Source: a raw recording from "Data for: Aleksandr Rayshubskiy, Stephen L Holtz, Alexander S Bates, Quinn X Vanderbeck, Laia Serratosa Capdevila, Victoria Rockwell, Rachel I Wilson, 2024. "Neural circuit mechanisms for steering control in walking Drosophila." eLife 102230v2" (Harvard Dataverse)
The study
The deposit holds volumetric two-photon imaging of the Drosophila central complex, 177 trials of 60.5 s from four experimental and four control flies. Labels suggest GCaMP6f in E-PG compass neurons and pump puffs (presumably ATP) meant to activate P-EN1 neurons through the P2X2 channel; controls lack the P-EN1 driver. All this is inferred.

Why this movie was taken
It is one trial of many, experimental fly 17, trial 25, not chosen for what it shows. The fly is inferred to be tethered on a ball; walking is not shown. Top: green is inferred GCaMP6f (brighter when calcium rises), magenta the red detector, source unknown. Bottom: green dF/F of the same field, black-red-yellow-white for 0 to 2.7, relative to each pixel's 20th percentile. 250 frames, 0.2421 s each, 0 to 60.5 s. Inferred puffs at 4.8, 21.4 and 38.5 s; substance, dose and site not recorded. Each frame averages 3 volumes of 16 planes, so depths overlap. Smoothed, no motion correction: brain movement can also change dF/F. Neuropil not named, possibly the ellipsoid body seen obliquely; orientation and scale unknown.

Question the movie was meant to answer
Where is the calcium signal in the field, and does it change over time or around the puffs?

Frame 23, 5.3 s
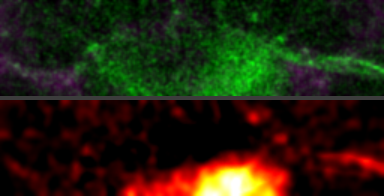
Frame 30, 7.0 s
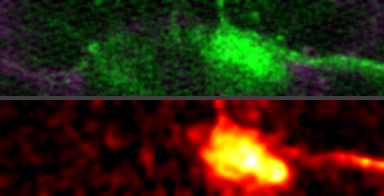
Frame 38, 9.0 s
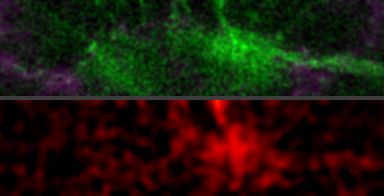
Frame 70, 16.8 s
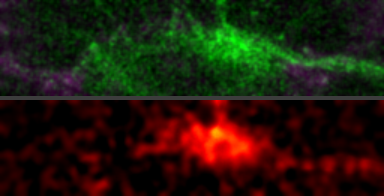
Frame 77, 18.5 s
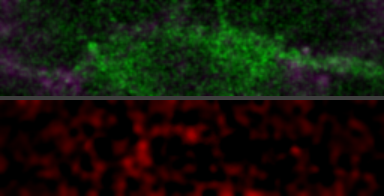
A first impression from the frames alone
After every puff, activity returns in the same order: low arbors, lobe, medial arbors. Seen: after the three puffs lobe activity is present at 6.8 to 7.0, 23.8 and 41.3 s, followed by more medial activity at 8.5, 24.1 and 42.5 s. After the third puff it reaches, by 44.7 s, arbors close to those active at 36.2 s before the puff. Inference: this could be a compensatory turn toward a held goal, correction by an external cue, or relaxation of the network. Each would show a restoring process distinct from the imposed displacement. Medial moves also occur without puffs.

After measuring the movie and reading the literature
Puffs displace fly compass; return is incomplete
In this fly all six puffs threw the internal compass signal to the same low spot, from which it climbed back up the same side, but it seldom returned promptly to where it had been, and the authors already report both jumps and partial returns.

Two tests this claim needs come first. Whether the fly turned cannot be tested, since walking is not shown. Whether the bump goes back to its earlier place came out against a prompt return: in 11 measurable puffs from two flies it came within 22.5 degrees 3-6 s later in 4 of 11, against 65% of 46 no-puff windows, and it beat the base rate in 2 of 11 (shuffle p 0.20). Undisturbed bumps are a generous comparison, so this limits the idea rather than refuting it.

Compass neurons of the ellipsoid body carry one patch of activity, the bump, standing for heading. A puff of ATP on P-EN1 dendrites is meant to make the ring register a turn that did not happen.

What is seen is a puff-locked displacement. In 16 of 17 puffs (two flies, four movies) a fixed low-right region brightens more than in any no-puff window. In a control movie the same place changes by at most 0.18, though two of nine puffs slightly exceed its own no-puff maximum and a left-side bump grew after its last three puffs.

From the low spot the brightest region moves to the right lobe after 6 of 6 puffs in fly 17. It then becomes medial after 2 of 3 puffs in this movie and 0 of 3 in the other. After the puff at 21.4 s the lobe remains brighter than the medial arbors. Peak times do run low, lobe, medial after all three puffs, but lobe and low can rise together. In fly 19 the exit side varies. Without puffs the low region never passes 0.43, whereas lobe-to-medial and medial-to-lobe moves are equally common (71 and 73 of 119 windows).

The ordinary account is that the pipette fixes the landing site, this fly's usual bump is dorsal and right, and a bump travelling between them crosses the lobe. Turning, wandering and relaxation cannot be separated here. Depth averaging and the cut-off ring blur positions, and may make neighbouring regions rise together, but brain shift was at most 0.6 px.

The source, opened in checks, already says that the bump tends to jump to the same location, that a compensatory turn follows, and that it returns in 40% of trials with variable delay; the Figure 4 captions describe this. Green and colleagues 2019, cited there, could not be opened.

So the observation is partly confirmed, the restoring interpretation only partly supported, and the phenomenon is in the source. A first climb that slips back after 4 of 6 puffs in fly 17 is a faint leftover that wandering could equally produce.

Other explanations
1) Wandering within a preferred dorsal-right sector after a forced jump. For: lobe-to-medial and medial-to-lobe are equally common without puffs (71 and 73 of 119 windows); returns do not beat base rate. Against: lobe leads medial outside puffs (r 0.31 at 3 frames), and the climb from low follows 6 of 6 puffs. About 30% as main driver.
2) Passive network relaxation or decay of P-EN1 drive. For: similar delay in all 6 fly-17 puffs. Against: after puff 3 signal nearly vanishes (40.4-40.9 s) then reappears in the lobe; fly 19 paths vary. About 15%.
3) Correction by an external visual cue: untested, the passages read do not settle whether one was shown; about 5%.
4) Movement, projection or averaging. Each frame averages 16 planes and 3 volumes, so depths overlap and positions are not true ring angles; this and spread of the bright patch can make low and lobe rise together, and slow indicator decay (GCaMP) can blur steps. They do not explain a puff-locked change of place (shift at most 0.6 px). Under 3% for the whole effect.

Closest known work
Nearest, opened: PMC12279373, the same experiment, with the same fixed-location jump and a return in a minority of trials. Different here: raw, unselected puffs and the arbor-by-arbor path. Nothing established is left as new. Green et al. 2019: cited by the source for the method and the compensatory turn; not found in searches, not opened. PMC10881397 (passages opened): ATP/P2X2 in PFL2 cells and jumps of the visual scene followed by corrective turns; other cells and perturbation. PMC5440168 (passages opened): P-ENs excite E-PGs with a directional shift; no puff test in passages read. PMC10881393 and PMC12714015: abstracts only.

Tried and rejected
Return-to-prior test: 11 usable puffs, came out against a prompt return and not significant by shuffling (two flies mixed, low power). Ball rotation before or after return, and cue on or off: cannot be run, no such data. Whole-ring angle for fly 17: bottom out of frame. fly19 trial11 as no-puff null: unusable. Motion and duplicated frames: rejected. My earlier statement that the order held 3/3 was narrowed after the dominance test. First script failed on an import.

